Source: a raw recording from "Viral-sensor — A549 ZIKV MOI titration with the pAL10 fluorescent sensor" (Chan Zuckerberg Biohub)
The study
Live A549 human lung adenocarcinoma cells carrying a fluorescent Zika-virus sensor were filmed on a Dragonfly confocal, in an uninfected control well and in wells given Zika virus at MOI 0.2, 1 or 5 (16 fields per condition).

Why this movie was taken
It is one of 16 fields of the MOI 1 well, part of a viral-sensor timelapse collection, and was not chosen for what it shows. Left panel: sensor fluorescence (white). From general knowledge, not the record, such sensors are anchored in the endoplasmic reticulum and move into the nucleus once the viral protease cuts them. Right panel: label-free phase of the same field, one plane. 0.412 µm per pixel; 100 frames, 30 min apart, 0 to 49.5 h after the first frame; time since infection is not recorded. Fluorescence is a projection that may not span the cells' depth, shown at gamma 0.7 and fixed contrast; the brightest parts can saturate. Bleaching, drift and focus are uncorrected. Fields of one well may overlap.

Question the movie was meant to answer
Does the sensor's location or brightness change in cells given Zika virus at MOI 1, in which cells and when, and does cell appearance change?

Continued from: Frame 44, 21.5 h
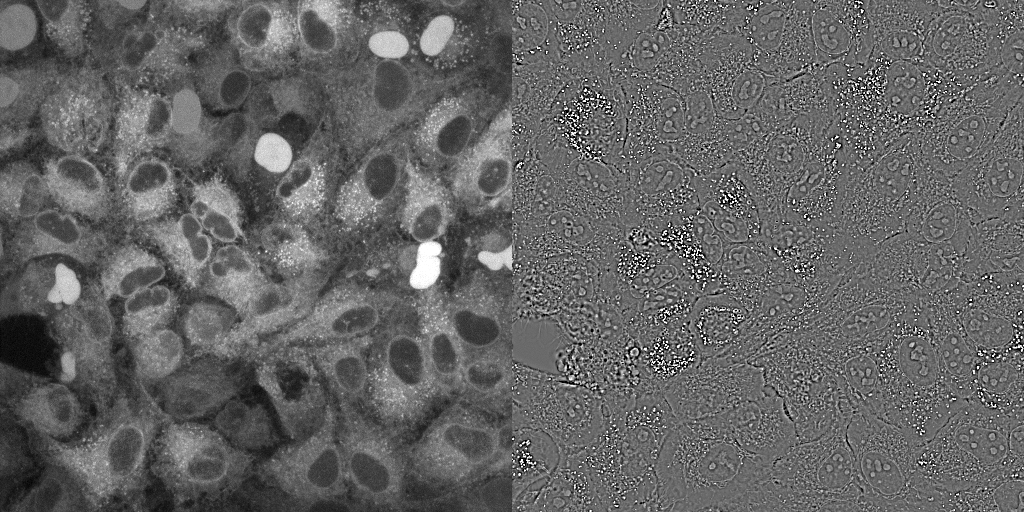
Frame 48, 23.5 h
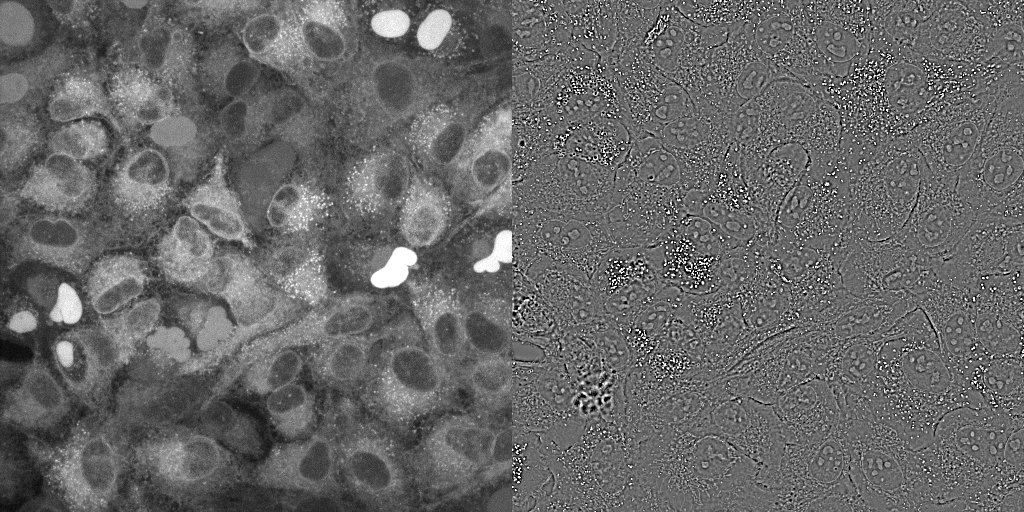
Freed sensor follows the cell cycle in three places. The upper-middle nucleus stays filled and bright through 23.0 h; by 23.5 h it has vanished, and an even, dimmer signal occupies its place and the previously sensor-poor area beside it. Phase outlines a rounded cell there, so the envelope has probably broken down at mitotic entry, diluting soluble sensor through the cytoplasm; daughters would confirm this over rupture. In the left cluster, the cell that rounded and split at 21.0 h now has two compact nuclei that reappear at 22.0 h and brighten through 23.5 h, as expected if its daughters re-import soluble sensor.

The two left-central daughters born at about 21.5 h have smoothly filled nuclei by 22.0 to 22.5 h, brighten by about half by 23.5 h and become deeply lobed. Their mother's nucleus was hazy but still darker than its perinuclear ER, so cleavage shows clearly only after division; the lobes could reflect uneven envelope reassembly or viral membrane remodelling. In the right-hand filled cells, a faint rounded region is now visible against each indented nucleus.

ER-bound cells still divide: an upper-left cell splits by 22.0 h and the lower-central one by 22.5 h, and both pairs regain rims. The blebbed left cell has lost its sensor by 22.0 h and compacts without daughters, as a corpse would.

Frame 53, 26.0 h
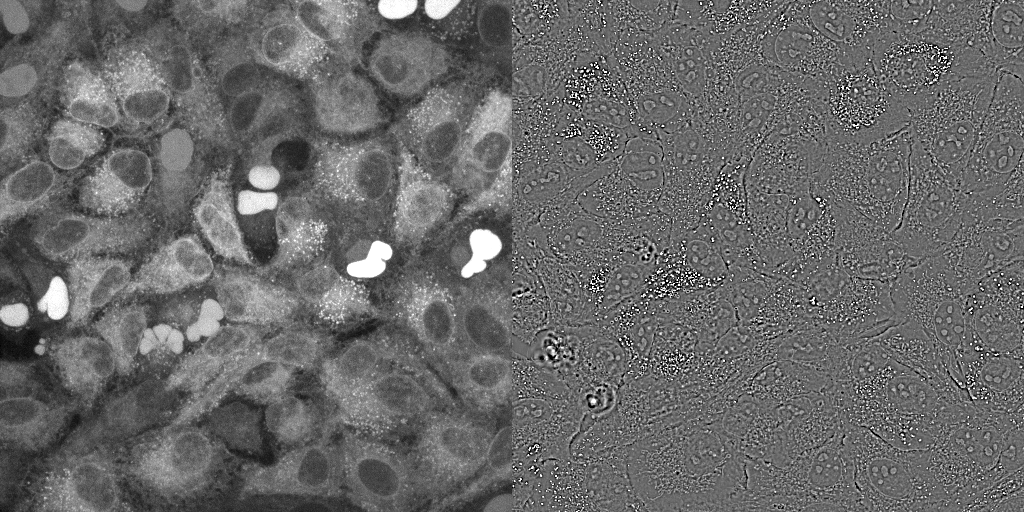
The filled upper-middle cell divided rather than ruptured. At 24.0 h its diffuse signal was separating into two cells, and by 24.5 h two compact nuclei were bright against much darker cytoplasm. The daughters therefore re-imported soluble sensor quickly, within about half an hour; the brightness partly reflects concentration into small nuclei, so it need not mean new cleavage.

In contrast, an upper-right cell, rimmed at 24.5 h, had a chromosome-excluded centre at 25.0 h and split by 25.5 h; its daughters show no bright nuclear filling, as expected for ER-bound sensor.

The two deeply lobed left-central nuclei brighten gradually, consistent with continuing cleavage.

In the left cluster, the filled nucleus of one newly divided daughter brightens in a dark, depleted cytoplasm, then disappears between 25.0 and 25.5 h. By 26.0 h small sensor-bright fragments lie near its former place, where phase shows a shrunken, blebbed cell. This is probably apoptosis about 4 h after its birth and the second likely death of a sensor-filled cell here, though viral causation is unproven. The first, blebbed since 21.5 h, has compacted to a refractile body with a trailing strand.

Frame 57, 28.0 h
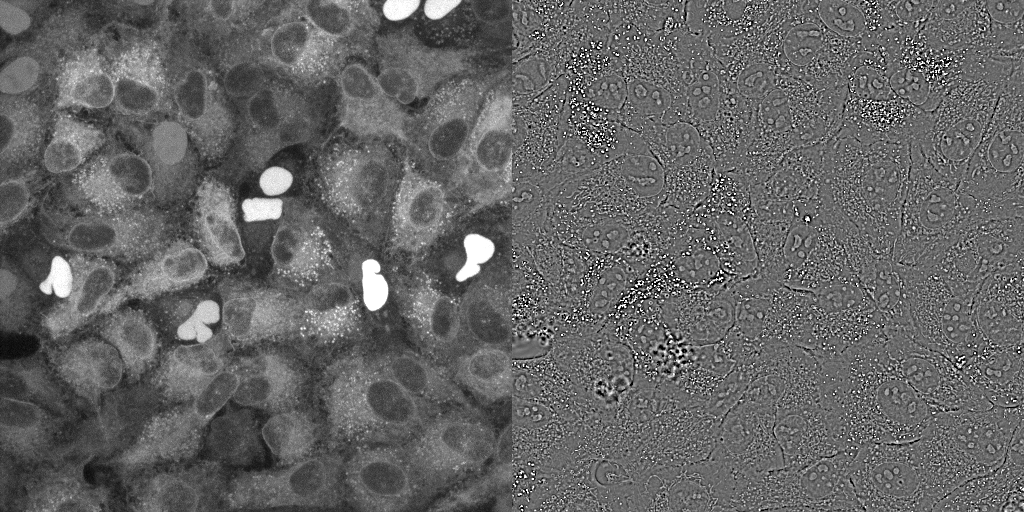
Sensor-filled cells keep dying in the left cluster and beside it while their uncut neighbours remain intact. One of the two deeply lobed left-central sisters, filled since about 22 h, keeps its nuclear signal through 27.0 h but has lost it by 27.5 h, leaving only a small bright body. In phase, a coarse, blebbed cell appears there and persists at 28.0 h. Mitosis would spread soluble sensor through the cytoplasm and then give daughters, so death with leakage or breakdown of the sensor is more likely, about 5 h after filling. Its sister remains bright and lobed.

The filled nucleus at the left edge, which belongs to the other daughter of the cell that divided at 21 h, shrinks by 27.0 h, fades to a remnant and is gone by 28.0 h, beside coarse debris. It probably died too, about 2 h after its sister, although exit from the field is possible. The earlier refractile body has broken into coarse blebs, supporting death there. Viral causation remains unproven.

The filled upper-middle daughters stay bright, whereas the upper-right daughters now have dark, rimmed nuclei, as expected for uncut sensor. No new nucleus has clearly filled.

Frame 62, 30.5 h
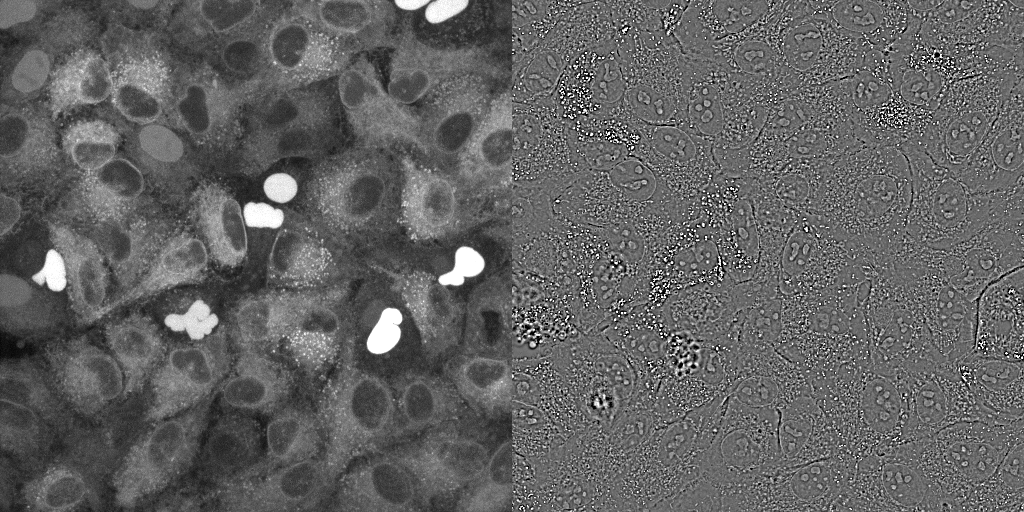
Cells that have freed sensor keep delivering it to the nucleus, while no further cell clearly begins to. The surviving lobed left-central nucleus brightens gradually through 30.5 h, though it is still short of saturation, and becomes more deeply lobed; compaction may contribute. It has now outlived its sister by about 3 h, so even cells with the same birth and filling time do not die on a fixed schedule. The right-central filled nucleus shifts and broadens but keeps its notch, which still holds a faint, rounded cytoplasmic region. Its cytoplasm is much darker than that of uncut neighbours, as expected if cleavage has depleted its ER-bound pool. The long-filled upper-left nuclei stay only moderately bright, perhaps because those cells hold less sensor.

The blebbed cells at left do not recover. Two contract into tighter clusters without daughters, supporting death.

Uncut-sensor cells still cycle: a right-edge cell has contracted by 30.5 h around an ER-poor centre, probably mitotic. Bright perinuclear puncta persist in several rimmed cells, perhaps vesicles or clumped membrane. Rimmed nuclei darken together at 30.5 h, again probably focus.

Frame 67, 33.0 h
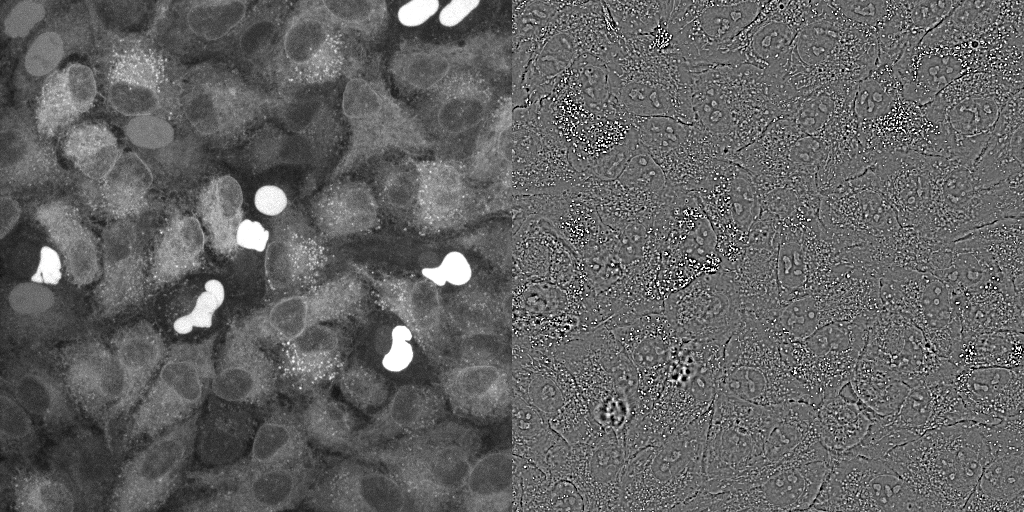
Cells with ER-bound sensor keep completing division, while those with freed sensor hold it in increasingly deformed nuclei. A central-right cell still has a rimmed nucleus at 31.0 h, but by 31.5 h it has contracted on retraction fibres around an ER-poor centre, probably condensed chromosomes. It splits by 32.0 h, and its daughters spread to close the gap without bright nuclear filling, as expected for uncut sensor. A lower-central cell has a ragged chromosome-excluded centre at 32.5 h and has probably divided by 33.0 h.

The lobed left-central nucleus stretches from a compact cluster into a beaded chain and goes on brightening until it nears saturation by 32.5 h, consistent with continued import. The right-central nucleus, already saturated, narrows to a deeper waist, so its import cannot be judged. Cytoskeletal forces or viral membrane remodelling could shape them; neither has fragmented into death. A left-edge nucleus, already grey at 30.5 h, is more evident as it moves inward, but its level holds steady, so it is not newly filled. The blebbed cells remain unrecovered, and rimmed nuclei grey together again, probably from focus.

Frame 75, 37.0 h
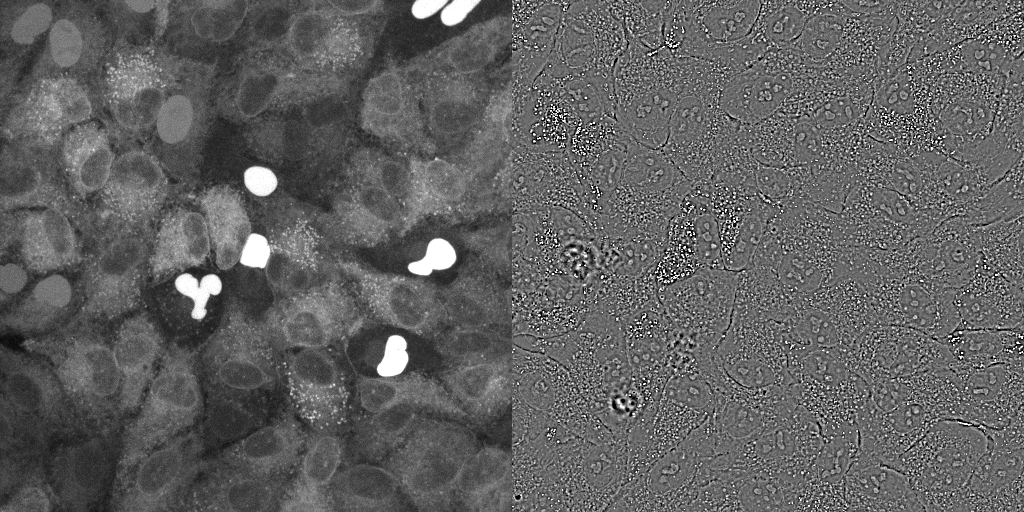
One left-cluster cell with freed sensor dies while its neighbour divides, so nuclear filling does not commit these cells to a single fate. The near-saturated nucleus there is intact at 33.5 h but gone by 34.5 h, and phase shows a coarse, blebbed cell beside its former place that contracts without producing daughters. Death with loss of the sensor is likely, though its viral cause remains unproven.

The adjacent grey nucleus disperses into an even cytoplasmic signal by 34.5 h. That cell is rounded with a darker centre at 35.0 h, and two bodies separate by 35.5 h. Both daughters have evenly filled nuclei by 36.5 h, again fitting soluble sensor released at envelope breakdown and re-imported.

By contrast, the lower-central daughters spread with rimmed nuclei, confirming that division with ER-bound sensor. The beaded left-central nucleus folds into a three-lobed form by 34.5 h and survives in a dark cytoplasm. No additional interphase nucleus clearly fills.

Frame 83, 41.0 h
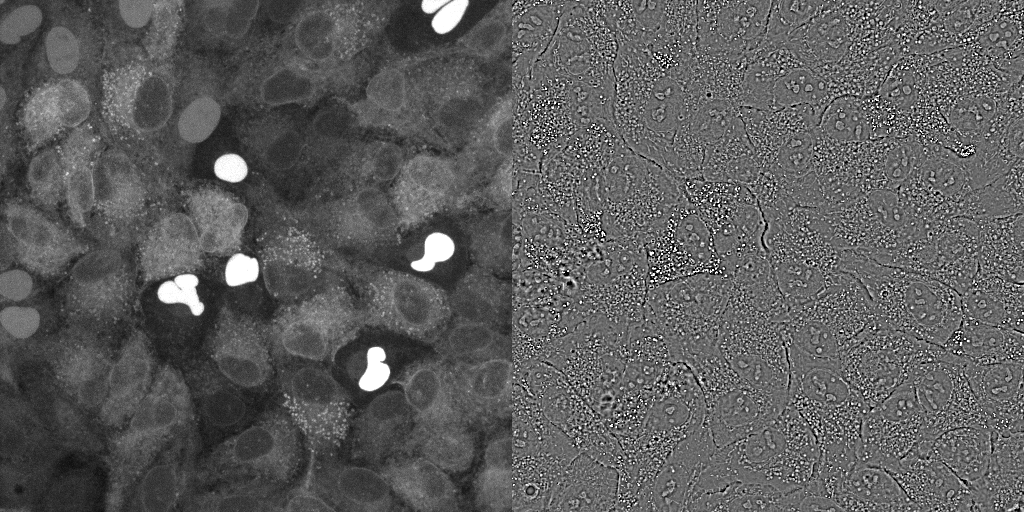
Freed sensor stays stably inside the surviving filled nuclei for these 4 h: no further filled cell dies or clearly divides, and no new nucleus convincingly fills. The three-lobed left-central nucleus, the upper-middle daughters and the right-hand pair all remain near saturation in dark cytoplasm, so cells with probable cleavage can outlive their lost neighbours by many hours. The left-edge daughters also stay filled, but much more dimly, perhaps because they contain less sensor. Cells with ER-bound sensor still cycle: a lower-right cell has a ragged chromosome-excluded centre at 38.0 h, and rimmed nuclei are back there soon after.

A neighbouring cell with bright ER-bound sensor reshapes its rimmed nucleus into a bent or lobed form from 38.5 to 40.5 h without filling. Nuclear deformation therefore need not follow cleavage here. Brief darkening of many rimmed nuclei at 40.5 h reverses by 41.0 h, again probably focus.

The blebbed remains at left break up or disperse, and the compact lower one loses its round, refractile form by 39.0 h, supporting death. The surrounding epithelium stays largely intact, with perinuclear puncta persisting in several uncut cells.

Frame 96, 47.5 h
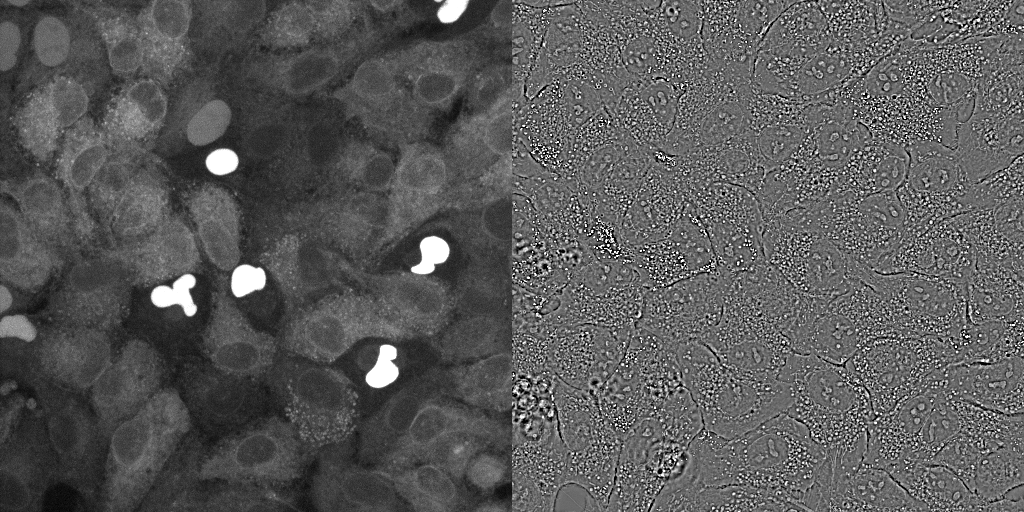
Division picks up again among cells with ER-bound sensor. A puncta-rich upper-left cell and an upper-right cell both have ER-free centres at 45.0 h and split by 45.5 to 46.0 h, a left-central cell rounds at 45.5 h, and a cell near the top is mitotic at 46.0 h. Their daughters regain rimmed nuclei, so cycling continues in uncut cells late in the movie.

The filled cells neither divide nor die, and the brightest nuclei stay saturated. One of the dimmer left-edge daughters elongates and gains roughly a fifth in nuclear signal while the sheet around it dims, suggesting continued import. In the right-hand and lower-right cells, the nucleus still curves around the faint, rounded cytoplasmic region in its notch. In other work, Zika gathers ER into a mostly ring-shaped compartment beside the nucleus, usually around the centrosome and Golgi (PMC13517270). That could explain this shape, but nothing here labels virus. No additional interphase nucleus has convincingly filled.

Two more coarse, blebbed bodies appear in phase, one at 45.5 h near the lower edge, the other at the left edge by 47.5 h. The first overlaps an intact, rimmed cell, so it may be a corpse resting on top. The second lies where a rounded, sensor-bearing body enters at 46.5 h and fragments, suggesting a dying cell, though it may have drifted in.

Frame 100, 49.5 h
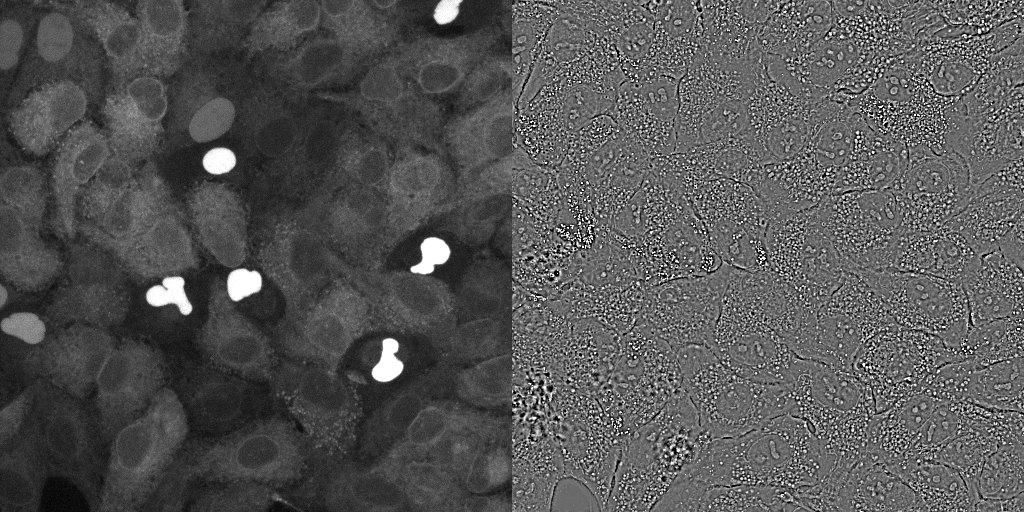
Freed sensor remains nuclear through the end of the movie, and no surviving filled cell visibly dies or divides in these last 2 h. The brightest nuclei stay near saturation in dark cytoplasm, so further import cannot be judged. The rounded region persists in the notch of the lower-right nucleus, and a similar one lies beside the central filled nucleus. This stability favours an organised juxtanuclear compartment, possibly viral, over a passing fold; in other work the Zika compartment forms around the centrosome and Golgi (PMC13517270), so those organelles alone could look similar.

No new nucleus convincingly fills. One elongated central cell's nuclear outline becomes hazier, but its nucleus stays no brighter than its cytoplasm, so overlying ER could explain it. The left-edge blebbed body loosens into scattered vesicles, and its nearby sensor-bearing fragments disperse, consistent with a disintegrating corpse.

By 49.5 h, probable cleavage remains confined to a minority of cells. Some died, others divided or survived for many hours, while most of the sheet kept its sensor on the ER. Without viral staining, infection of any one cell remains an inference.

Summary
These A549 cells hold most of their sensor on the ER and nuclear envelope; probable cleavage frees it to enter the nucleus. At 0 h most nuclei are rimmed and darker than nearby ER, but two at the upper-left edge are already filled. An upper-middle nucleus overtakes its surroundings from 11.0 h and two dim lower-left nuclei fill between 11.5 and 14.5 h; a left-edge cluster of three and two right-edge nuclei fill by 15.0 to 15.5 h, two upper-right nuclei by 16.5 to 17.5 h, and two left-central nuclei by 22.0 to 22.5 h. No later interphase nucleus convincingly fills. The brightest saturate and often become lobed in dark cytoplasm.

Uncut cells divide throughout and regain ER rims. Three filled cells clearly divide (14.5–15.5, 23.5–24.5 and 34.5–36.5 h) and a fourth probably does (19.5–22.0 h), releasing sensor at envelope breakdown and re-importing it. Five filled cells in or beside the left cluster probably die, the first by 21.5–22.0 h after its nucleus fragments and the last by 34.5 h, while others survive to 49.5 h. The sheet closes most of its gaps.

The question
Largely answered for location. Sensor moves into the nucleus in a minority of cells, mainly from 11 to 22.5 h; comparing 9.5, 19.5 and 30.5 h shows nuclear filling, brightening and cytoplasmic depletion. In three fields of the uninfected well, no lasting saturated nuclei appear, whereas another MOI 1 field and an MOI 0.2 field contain them, so lasting, intense filling goes with virus in the fields compared. Shared greying and darkening of rimmed nuclei is probably focus. The late fall in ER signal, about half here, also occurs in the control fields (roughly 30 to 50%), so bleaching or lower expression explains it better than infection. Phase changes little when nuclei fill; blebbed, shrunken cells follow from 21.5 h, and several match lost filled nuclei. Nuclear lobing also occurs without filling. Viral causation in any one cell is unproven: there is no viral stain, the control fields are few and start sparser, infection time is unknown, and two nuclei were filled from the start.

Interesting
1. Nuclei often fill in sister pairs: the left-gap, right-edge, upper-right and left-central pairs each trace to one division, about 2, 2, 8 and 1 h before filling. Infection of the mother, inherited by both daughters, would explain this; mitosis itself might instead speed cleavage or import. The lineages are clear, the cause is a guess. Compare lineages across all infected fields, and block division or stain NS3 in mothers and daughters.

2. A rounded cytoplasmic region sits against filled nuclei, in the left cluster by 18 h and in both right-hand cells from 22.5 to 49.5 h. It could be a Zika replication compartment, which in other work forms beside the nucleus around the centrosome and Golgi (PMC13517270), or those organelles alone. The shape is clear, its identity uncertain. Stain dsRNA, NS3, Golgi and microtubules, or use correlative electron microscopy.

3. Filled nuclei may be of two kinds. The upper-left ones stay smooth and moderate, and at least one divides; others saturate, lobe and empty their cytoplasm. The first could hold soluble sensor without infection, or simply express less; one dim left-edge nucleus still gained signal late. Moderately unsure. Add an NS2B-NS3 inhibitor or uncleavable sensor, then stain for viral protein. Sensor puncta are a poorer marker: they rise near 20 h and fall late in uninfected fields too.

